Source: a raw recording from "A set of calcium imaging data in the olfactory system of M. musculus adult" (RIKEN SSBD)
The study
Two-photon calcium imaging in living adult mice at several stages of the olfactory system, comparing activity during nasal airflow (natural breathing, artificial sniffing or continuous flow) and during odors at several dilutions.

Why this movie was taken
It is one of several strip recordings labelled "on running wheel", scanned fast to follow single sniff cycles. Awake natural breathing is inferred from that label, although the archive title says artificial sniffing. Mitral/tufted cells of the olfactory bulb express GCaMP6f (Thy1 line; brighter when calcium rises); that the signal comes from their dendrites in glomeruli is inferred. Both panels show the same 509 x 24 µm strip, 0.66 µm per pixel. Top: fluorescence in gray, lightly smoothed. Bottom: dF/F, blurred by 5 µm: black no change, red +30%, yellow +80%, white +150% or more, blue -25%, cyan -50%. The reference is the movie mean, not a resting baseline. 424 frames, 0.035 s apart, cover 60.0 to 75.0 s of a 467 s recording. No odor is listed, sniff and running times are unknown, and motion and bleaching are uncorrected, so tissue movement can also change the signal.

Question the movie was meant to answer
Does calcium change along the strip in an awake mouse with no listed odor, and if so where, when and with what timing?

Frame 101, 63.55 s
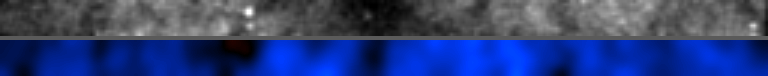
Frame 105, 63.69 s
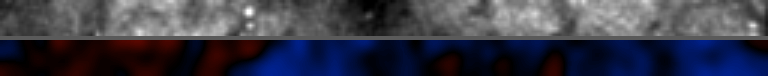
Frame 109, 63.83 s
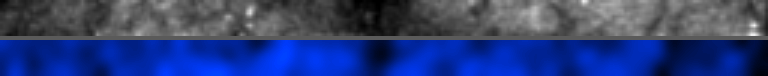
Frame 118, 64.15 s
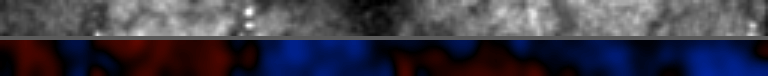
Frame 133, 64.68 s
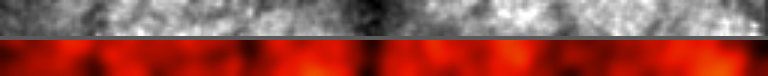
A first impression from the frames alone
One territory tends to join shared excitation late and leave it late. Frames: this stretch lags at several recoveries. It is well below its mean, with a sharp edge at the puncta, at 62.55, 63.69, 64.15, 68.72, 68.97 and 71.77 s, while other neuropil is at or above its mean. It also outlasts its neighbours at two endings: raised at 65.32-66.42 s while neuropil before the puncta is at or below its mean, and last to fall at 68.05-68.12 s. The notes treat these as separate lags; together they look like a slow follower. Inference: it may receive slower or more indirect drive, hold more late-firing mitral than early tufted dendrite, or be released late from local inhibition. Counterexample: it fell first at 74.86-75.00 s.

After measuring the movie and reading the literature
One bulb territory slowly follows its neighbours' shared activity
In one 15-second movie of the smell-processing region of a mouse presumed awake, with no odor listed, one sharply bounded patch of six moves promptly with its neighbours but also carries a slower trace of their shared activity, so it tends to lag when that activity returns and, more clearly, when it fades.

First, what could not be tested: there is no breathing or running trace, no calcium-independent channel, and only 15 of 467 s. The cause of the lag is therefore open.

The strip crosses six glomerulus-sized territories whose calcium mostly moves together. The first reader noticed that one, between paired puncta and a dim gap, seemed to join late and leave late. The pattern is in the pixels: 11 of 11 listed frames have the stated sign against the territory before the puncta, at 0.15-0.32 dF/F with frame noise of 0.04. Against the median of the others it is later at 5 of 6 rises and 6 of 7 falls. Yet it is the latest of all six at 0 of 6 rises and 3 of 7 falls, so 'late' is a tendency, clearer on falls.

Over the whole movie its lead/lag asymmetry is +0.33, while the other five lie at or below zero; 0 of 1000 surrogates reach it, and both halves agree. Along the strip the effect begins at the puncta and ends at the dim gap, which suggests one anatomical unit, though that it is a glomerulus is inferred.

There is almost no lag above 2.5 Hz and a growing one below. A prompt copy plus a slow leaky component raises cross-validated R2 from 0.68 to 0.86, and predicts the unseen half better (0.51 to 0.74, 0.64 to 0.84). Controls recover an imposed filter and not an instantaneous copy, though a short delay also produces asymmetry.

Against this reading: the time constant shifts between 0.2 and 2.5 s with reference and excerpt, the slow weight turns negative with one neighbour alone, and removing puncta brightness shrinks the gain to 0.42->0.52.

Across four movies, 3 of 22 territories follow slowly by corrected test. Only two have a substantial slow component, and the second mostly loses its gain after drift removal.

Could processing produce it? Spatial blur and the movie-mean reference are the same for all territories and add no delay. Averaging over territories could not create a border-limited lag. The excerpt could: with 13 scored events, an independent slow input remains possible, as does axial motion.

The nearest paper opened reports slow, facilitating and tonic dynamics differing between glomeruli under odor. Another supposed that the shared sniff-driven signal affects awake glomeruli equally. What is left as new is a different slow filter of the shared no-odor signal. The source paper could not be read.

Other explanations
(a) An independent slow input (state, ambient odor), partly shared with E, that happened to follow the shared events: about 18%. For: C and E both stay high at 65-67 s, and the slow weight is negative with E alone. Against: 0/1000 phase and 0 circular-shift exceedances, and the gain persists without 64.3-67.3 s and without E.
(b) C is ordinary and its neighbours adapt faster: about 10%. The filter is invertible. Against: with C left out the other five show little mutual lag (-0.07 to +0.05).
(c) Slow indicator or calcium handling in C: about 8%. Against: pure low-pass fits worse (0.758 v 0.862) and fast components are unlagged. A mixture of fast and slow compartments would pass.
(d) Tissue motion or focus: about 7%. Against: lateral shifts are sub-pixel, and the plateau ends at anatomical borders. For: regressing puncta brightness, an imperfect axial proxy, reduces the fit gain. Axial motion is not excluded, and a common fast motion signal would make the zero lag above 2.5 Hz uninformative.
(e) Scan timing or display: about 2%. Lags are not monotonic along x; both panels agree.

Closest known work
Nearest: PMC8059884 (opened in passages), glutamate onto mitral/tufted (M/T) dendrites, anesthetized and awake. Same: glomeruli differ in slow dynamics (tonic, facilitating, adapting, prolonged returns). Differs: odor-evoked. Left as new: a unit's slow filter of the shared signal with no listed odor.
PMC6597857 (opened in passages): single inhalations, anesthetized, GCaMP6f. Same: M/T response durations vary (mitral median 1309 ms, superficial tufted 788 ms). Differs: artificial inhalation, odor, cell by cell.
PMC3610170 (opened in passages): awake M/T glomeruli. Same: shared sniff-driven fluctuations. Differs: supposes sniffing affects glomeruli equally and uses one generic sniff shape.
PMC13116878 (opened in passages): glomerulus-specific basal activity, awake. Same: resting heterogeneity. Differs: passages read give levels, not relative timing.
PMC8578712 (opened in passages): blocking multisynaptic excitation modestly changes adaptation across inhalations; anesthetized, odor.
PMC8127944 (opened in passages): Thy1-GCaMP6f glomeruli, awake; lags to odor plumes, not to neighbours.
PMC7378796 (not opened; abstract opening seen): respiration locking and brain state.

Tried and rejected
Fixed delay: best is 0 frames; peak cross-correlation lag is only 13 ms. Single pure low-pass: worse than prompt plus slow. Slow drift: high-pass filtering leaves the asymmetry. One episode: deletions and halves leave it. A fixed 1 s memory: withdrawn, because tau ranges from 0.2 to 2.5 s with the reference and excerpt. 'Last to join': rejected, 0 of 6 rises. Lateral motion and display artefact: rejected. The frame-value part of a check crashed and was rerun in a check.

